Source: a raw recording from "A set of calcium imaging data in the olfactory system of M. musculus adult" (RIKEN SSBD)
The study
A collection of in vivo two-photon GCaMP recordings from sensory neurons, their axon terminals, and mitral/tufted cells of adult mice, made to compare activity during different nasal airflows (natural breathing, artificial sniffing, continuous flow) and during odors at several dilutions.

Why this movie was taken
It is one trial of a series pairing benzaldehyde or valeraldehyde with continuous or periodic airflow. Here it is benzaldehyde 1:100 with continuous airflow (both inferred from file labels; the odor itself may be pulsed). The tissue is olfactory bulb, mitral/tufted cells, inferred to be dendrites in glomeruli; the GCaMP variant is not recorded. Both panels show the same 509 x 24 µm strip, 0.66 µm per displayed pixel. Top: fluorescence (gray). Bottom: dF/F against the mean of 47-52 s: black no change, red +30%, yellow +80%, white +150% or more, blue -25%, cyan -50%. 207 frames, 0.106 s apart, each the mean of 3 scans, cover 47.0-68.8 s of a 76 s recording. Stimulus times are not recorded; onset near 54 s is inferred from other trials. dF/F is blurred (4 µm), detector offset is not subtracted, and motion and bleaching are not corrected.

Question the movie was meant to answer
Does calcium signal along this strip change around odor presentation under continuous airflow, and if so where, when and in which direction?

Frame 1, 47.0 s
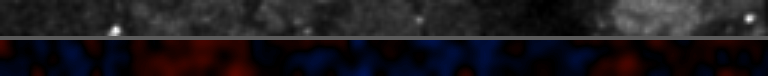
Mitral and tufted cells are the output neurons of the olfactory bulb, and this strip probably cuts through their dendritic tufts in a row of glomeruli. In each glomerulus, axons of sensory neurons expressing one receptor type release glutamate onto the tufts. The tufts depolarise and calcium enters, so GCaMP brightens. Periglomerular and short-axon cells inhibit tufts and sensory terminals, within and between glomeruli, so an odor can raise calcium in some and lower it in others. Nasal airflow itself can also drive sensory neurons, mechanically as well as chemically, and breathing normally paces this input. Continuous flow should weaken that rhythm, so the trial asks what benzaldehyde does to a steadily ventilated bulb.

At present, probably before odor, the network is at rest but not silent. One rounded neuropil patch near one end has the highest resting fluorescence, from denser tufts, more GCaMP or higher resting calcium; the small bright spots could be dendrite cross-sections. A patch roughly 80 µm wide, about the size of a glomerulus, sits modestly above its baseline mean, while much of the rest is slightly below. The coherence of that patch suggests spontaneous or airflow-driven tuft activity, though a single frame cannot exclude noise or tissue movement.

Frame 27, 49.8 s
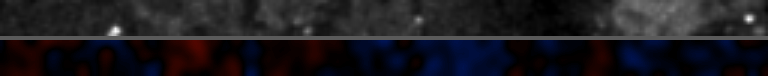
The tufts show no sustained change, only weak, brief fluctuations around rest, as expected if odor has not yet arrived. The roughly 80 µm patch that was raised by about 4-5% at 47.0 s lost its coherence within half a second, so it was at most a passing fluctuation. Near 48.8 s one mid-strip domain dipped by about 7% while its neighbour rose by about 5%, and both faded by 49.3 s. The end domain then rose by about 7-10% for 0.2-0.3 s near 49.2 s.

Such domains would fit tufts of one glomerulus fluctuating together; in other work, shared sensory input, glutamate spillover and gap junctions synchronise them. Opposite signs in neighbours could mean independent input or inhibition between glomeruli, but one pairing cannot show that, and slight axial movement remains possible.

No regular rhythm paces any glomerulus. In periodic-airflow trials of this series, several of these same glomeruli swing strongly every 0.6 s before odor, so steady flow appears to remove that pacing while leaving sparse spontaneous activity.

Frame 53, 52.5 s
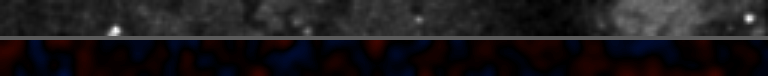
The tufts at one end of the strip probably fired a brief burst together. A domain at least 70 µm wide, extending to the cut edge, rose to roughly +10-15% at 52.1-52.2 s and was back near rest by 52.4 s. It resembles the smaller rise of the same domain near 49.2 s, so these tufts probably burst repeatedly at rest; it is a modest event, about four times the ordinary flicker of that tissue between bursts.

A weaker rise of about 5% came 0.1-0.2 s earlier in a mid-strip domain, and another of about 5% accompanied the burst in the domain beside it, while the brightest glomerulus stayed within about 2% of rest. That pattern argues against a change in illumination, and the fixed bright spots argue against lateral movement; a local axial shift remains possible.

Coming before the inferred odor onset, it is probably spontaneous or driven by the steady airflow. A glutamate volley could recruit tufts sharing a glomerulus, with inhibition helping to end it. The fall within about 0.3 s requires a fast GCaMP, if this is calcium. No sustained odor response has begun.

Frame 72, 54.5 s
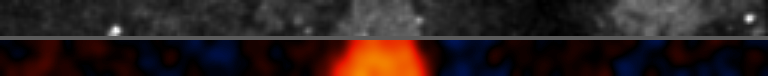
The tufts of one mid-strip glomerulus have switched on together, probably the first response to benzaldehyde. They were near rest at 54.4 s, but one frame later a domain about 50 µm wide had risen to roughly +50%, about four times the earlier burst. The neuropil itself brightens up to a sharp border beside a bright spot that stays in place, so lateral movement is an unlikely cause.

The timing fits the inferred onset near 54 s. Benzaldehyde would excite sensory neurons carrying a matching receptor; their axons converge here and release glutamate, and calcium probably enters the tufts through NMDA receptors and voltage-gated channels. External tufted cells probably help make the rise abrupt and shared.

The flanking tissue and the brightest glomerulus stay within flicker, so input is selective at this moment and surround inhibition is not yet evident. The end domain rose by only about 5% near 53.1 s and then faded, and it does not join this first rise.

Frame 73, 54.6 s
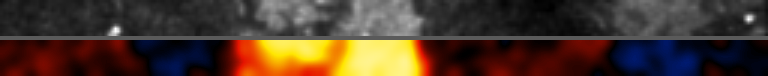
The tufts of a second glomerulus have joined the response, about one frame (0.1 s) after the first. This neighbouring domain, roughly 65 µm wide, was at rest at 54.5 s and now stands near +40-100%, while the first has climbed to about +110%. The second domain rose across its width within one frame, and a dimmer seam still separates the two, so a second set of sensory axons is more likely than slow spread from the first. The short lag recurs in a repeat benzaldehyde trial, so it probably reflects the time each input takes to reach threshold; in other work, such latency differences help encode odor identity. Glutamate spillover or lateral excitation could also produce it.

The second domain is uneven, so its tufts may be recruited unequally, though the uncorrected detector offset lowers dF/F in dim tissue. The first glomerulus keeps its sharp outer border. The brightest glomerulus has already dipped by about 7%, roughly four times its resting flicker, so a decrease starts within about 0.1 s of the first excitation. Fast inhibition between glomeruli or reduced sensory input could cause it.

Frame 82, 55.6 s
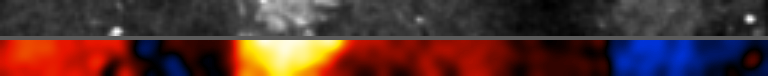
Benzaldehyde now drives a divided response: one glomerulus adapts, its neighbour sustains, and another is suppressed. The first glomerulus peaks near 54.6 s and falls smoothly to about +13% by 55.6 s. The second averages about +115% by 54.8 s, with its strongest tufts at +150% or more, and still averages about +100%. Both should receive the same odor stream, so odor withdrawal alone cannot explain the first one's decline. Receptor adaptation or periglomerular inhibition of tufts and sensory terminals probably contributes; in other work the glutamate input of the most sensitive glomeruli adapts most at high odor concentration (PMC8059884).

The end domain joins later, reaching about +60% near 55.0 s before falling to +20-30%, perhaps through weaker or slower sensory drive.

The brightest glomerulus falls to about −27% at 54.9 s and is near −17% at 55.6 s, with a sharp border. That fits interglomerular inhibition or loss of sensory input from tonically active tufts. Stable landmarks and the simultaneous opposite changes make motion or bleaching an unlikely sole cause.

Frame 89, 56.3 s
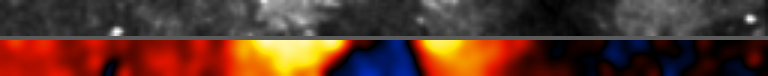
The odor response is moving between glomeruli: the first responder is now pushed below rest while a late neighbour switches on. The first glomerulus falls from about +13% to −9%. Just beyond the fixed bright spot, a domain about 50-70 µm wide climbs in two steps about 0.6 s apart, to +40% by 55.8 s and about +60% by 56.3 s. At 56.3 s tissue flanking the second glomerulus also steps up, to about +20%. The undershoot suggests active inhibition or loss of tonic drive, beyond simple adaptation. The late rise could reflect slow sensory recruitment or release from inhibition. An odor-off response is unlikely, because in valeraldehyde trials of this series odor-driven activity lasts about 6 s.

The brightest glomerulus rebounds to about −4% near 55.8 s, dips to −16% near 56.1 s and is close to rest by 56.3 s. This spacing matches the 0.6 s pulsing of the valeraldehyde responses under continuous airflow, so the odor probably arrives as pulses, each lowering calcium here before it recovers. The second glomerulus stays near +90%, so its drive persists.

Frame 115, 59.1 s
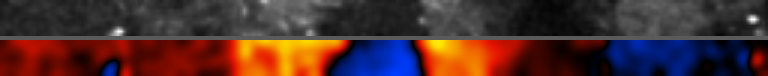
Most responding glomeruli now pulse together every 0.6 s on top of a lasting pattern, while the first responder goes silent below rest. The brightest glomerulus, the second glomerulus and the late domain each swing by roughly 10% either way, and the flank and end domain somewhat less. The fixed interval equals the artificial-sniff period of the periodic trials, so pulsed odor delivery is a better explanation than breathing or brain state. The glomeruli are not simply in unison: the end domain and second glomerulus crest about 0.1 s before the late domain, whereas a narrow strip at the second glomerulus's far edge crests when most of the others are dipping. Different mixtures of pulse-driven excitation and inhibition would produce such phases.

Beneath the rhythm the second glomerulus declines from about +85% to +60%, and the late domain averages about +65%. The first responder deepens from −9% to −23% with almost no pulsing, so its tufts ignore each odor pulse. Persistent inhibition or silenced sensory input would explain this. The silent first responder and the unmodulated dark gap argue against rhythmic movement as the source; a slow lateral drift of about 2 µm explains the paired rise and dip beside each bright spot.

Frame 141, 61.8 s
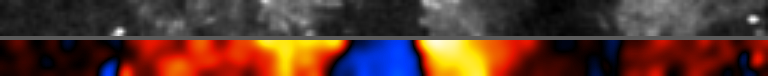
The 0.6 s pulsing stops after a last cycle near 60.4 s, so odor delivery probably ended here, yet much of the response outlasts it. In valeraldehyde trials of this series the same strip pulses over the same 6 s window and then returns close to rest within about half a second. In a repeat benzaldehyde trial the change comes 0.7 s later, matching its later onset, which favors a stimulus-locked cause over a shift in focus.

Once the pulses stop, the late domain rises from a mean of about +64% to +80%, the flank from +19% to +32%, and the brightest glomerulus from +2% to +12%. These new levels match the crests of their former rhythm, as if each odor pulse had been cutting a dip by inhibition that is now lifted. The end domain instead falls from about +15% to +4%, as expected of tufts each pulse was exciting. The second glomerulus stays near +60%.

The surviving activity suggests that benzaldehyde lingers at the receptors or that sensory neurons and tufts keep firing; other work has seen glutamate input to tufts return only slowly after some odors (PMC8059884). The first responder stays near −27%, without rebound.

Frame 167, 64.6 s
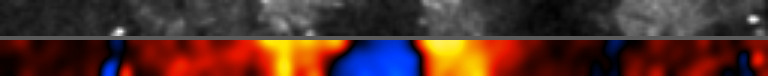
The remaining activity weakens slowly without changing its layout, and no 0.6 s pulsing returns, so this is probably an after-response running down once odor delivery has stopped. The late domain eases from a mean of about +80% to +70%, the second glomerulus from about +60% to +52%, and the flank loses most in proportion, from +29% to +18%. Gradual clearance of benzaldehyde from the nose or fading of prolonged sensory firing could produce this; receptor adaptation and periglomerular inhibition could also contribute.

The first responder stays near −27% with unchanged borders. Its suppression therefore persists several seconds after the probable end of odor, and with reduced excitation next door. Lasting inhibition is possible, but its sensory axons may also have lost their resting firing: in other work, suppressed tuft calcium nearly always came with suppressed glutamate input (PMC8059884). Its steadiness argues against bleaching as the main cause of the decline elsewhere.

The brightest glomerulus remains slightly raised, near +7%, and the end domain stays close to rest. Neuropil texture is stable, so focus has not obviously changed.

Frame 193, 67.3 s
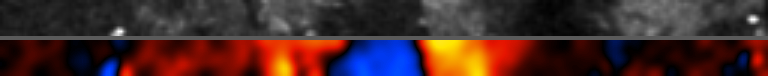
The second glomerulus is losing its after-response faster than the late domain. Calcium in its tufts falls from a mean of about +52% to +37%, with one narrow group of tufts holding up best. The late domain eases only from about +70% to +58%, while the flank drops from +18% to +13%. Uniform bleaching would not readily produce this difference. If benzaldehyde is clearing slowly, the input with the lower affinity should fade first; receptor adaptation specific to one input, or locally growing periglomerular inhibition, could also explain it.

The first responder stays near −28% even as the second glomerulus weakens, so its suppression probably does not depend on that neighbour alone. About 7 s after the odor pulses stopped it shows no rebound. In periodic-airflow trials of this series, sniff-locked swings in this same glomerulus vanish after benzaldehyde and do not return while sniffs continue, so its tufts appear disconnected from the airflow-driven input they normally follow. Silenced sensory neurons or sustained inhibition of their terminals would fit.

The brightest glomerulus drifts back toward rest, near +4%.

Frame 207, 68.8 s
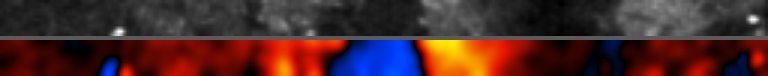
The glomeruli keep their divided layout to the end of the clip, but the after-response is still running down unevenly. The second glomerulus falls from about +36% to +30% over the last 1.5 s, while the late domain eases little and still averages about +56%. A lingering, slowly clearing odor or prolonged sensory firing would fit this better than continuing delivery, because pulsing ended about 8 s ago; the stimulus record is still needed to confirm that.

The first responder remains near −29%, so its brief excitation gave way to suppression lasting over 12 s and outlasting the probable odor. Lost sensory drive or persistent inhibition from periglomerular or short-axon cells would fit. The paired rise and dip around each bright spot come from a lateral drift of about 2 µm, too small to explain changes across whole domains, and the repeat trial shows the same layout.

The brightest glomerulus stays within a few percent of rest, and the end domain gives only a brief rise to about +11% near 68.5 s, resembling its bursts before odor. Calcium thus changed selectively, in both directions, and the clip shows no full recovery.

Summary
Mitral and tufted cells carry the olfactory bulb's output. Within each glomerulus, sensory axons sharing one receptor excite their tufts, while local interneurons inhibit tufts and sensory terminals. This strip probably crosses several glomeruli. Before odor, their tufts only flickered, with brief bursts in the end domain near 49.2 s and 52.1 s. At 54.5 s one mid-strip glomerulus switched on; its neighbour followed 0.1 s later, the brightest glomerulus dipped to −27%, and the end domain peaked at 55.0 s. The first responder fell below rest by 56.3 s and settled near −28%, while a late domain rose beside it from about 55.7 s. Until 60.4 s most responding glomeruli also swung every 0.6 s, each with its own phase, but the first responder did not. When this rhythm stopped, the late domain, flank and brightest glomerulus stepped up and the end domain fell. The rest then ran down slowly, fastest in the flank and second glomerulus. The likely logic is pulsed odor input giving excitation in some glomeruli and inhibition in others, followed by an after-response that outlasts the odor.

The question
The movie answers this largely. Calcium changes selectively and in both directions. At 54.5 s only the first glomerulus is active; by 56.3 s it is below rest between two raised domains, a layout that persists at 68.8 s. A repeat benzaldehyde trial gives the same layout and sequence, shifted with its onset, which makes motion or bleaching an unlikely cause. Valeraldehyde trials respond with a different pattern that pulses every 0.6 s from about 54.5 to 60.5 s and then collapses, so the odor window here probably ended near 60.4 s and benzaldehyde's effect outlasts it. Stimulus times remain unrecorded, so this is inference. As for continuous airflow, it lacks the strong 0.6 s swings that periodic airflow drives before odor in several of these glomeruli; the overall benzaldehyde layout is similar under both.

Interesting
1. The first responder is excited for about 1 s, then suppressed for over 12 s, past the probable end of odor, and it ignores the 0.6 s pulses. In periodic trials its sniff-locked swings vanish too. Silenced sensory neurons or lasting inhibition of their terminals could do this; in other work, suppressed tuft calcium nearly always came with suppressed glutamate input (PMC8059884). I am confident of the reversal, less so of its cause. Imaging sensory terminals and glutamate, with GABA receptors blocked locally, would test it.

2. When the pulses stop, the late domain, flank and brightest glomerulus rise to the crests of their former rhythm, as if each pulse had been inhibiting them. The step is clear and repeats; inhibition is a guess. Single odor pulses, with and without GABA block, would separate inhibition from reduced sensory input.

3. The benzaldehyde response outlasts the pulses by more than 8 s, whereas valeraldehyde's excitation ends within about half a second. Slow odor clearance or prolonged sensory firing could explain it. My confidence is moderate, because stimulus times are inferred. Measuring odor in the nasal air, varying concentration and recording until recovery would decide.

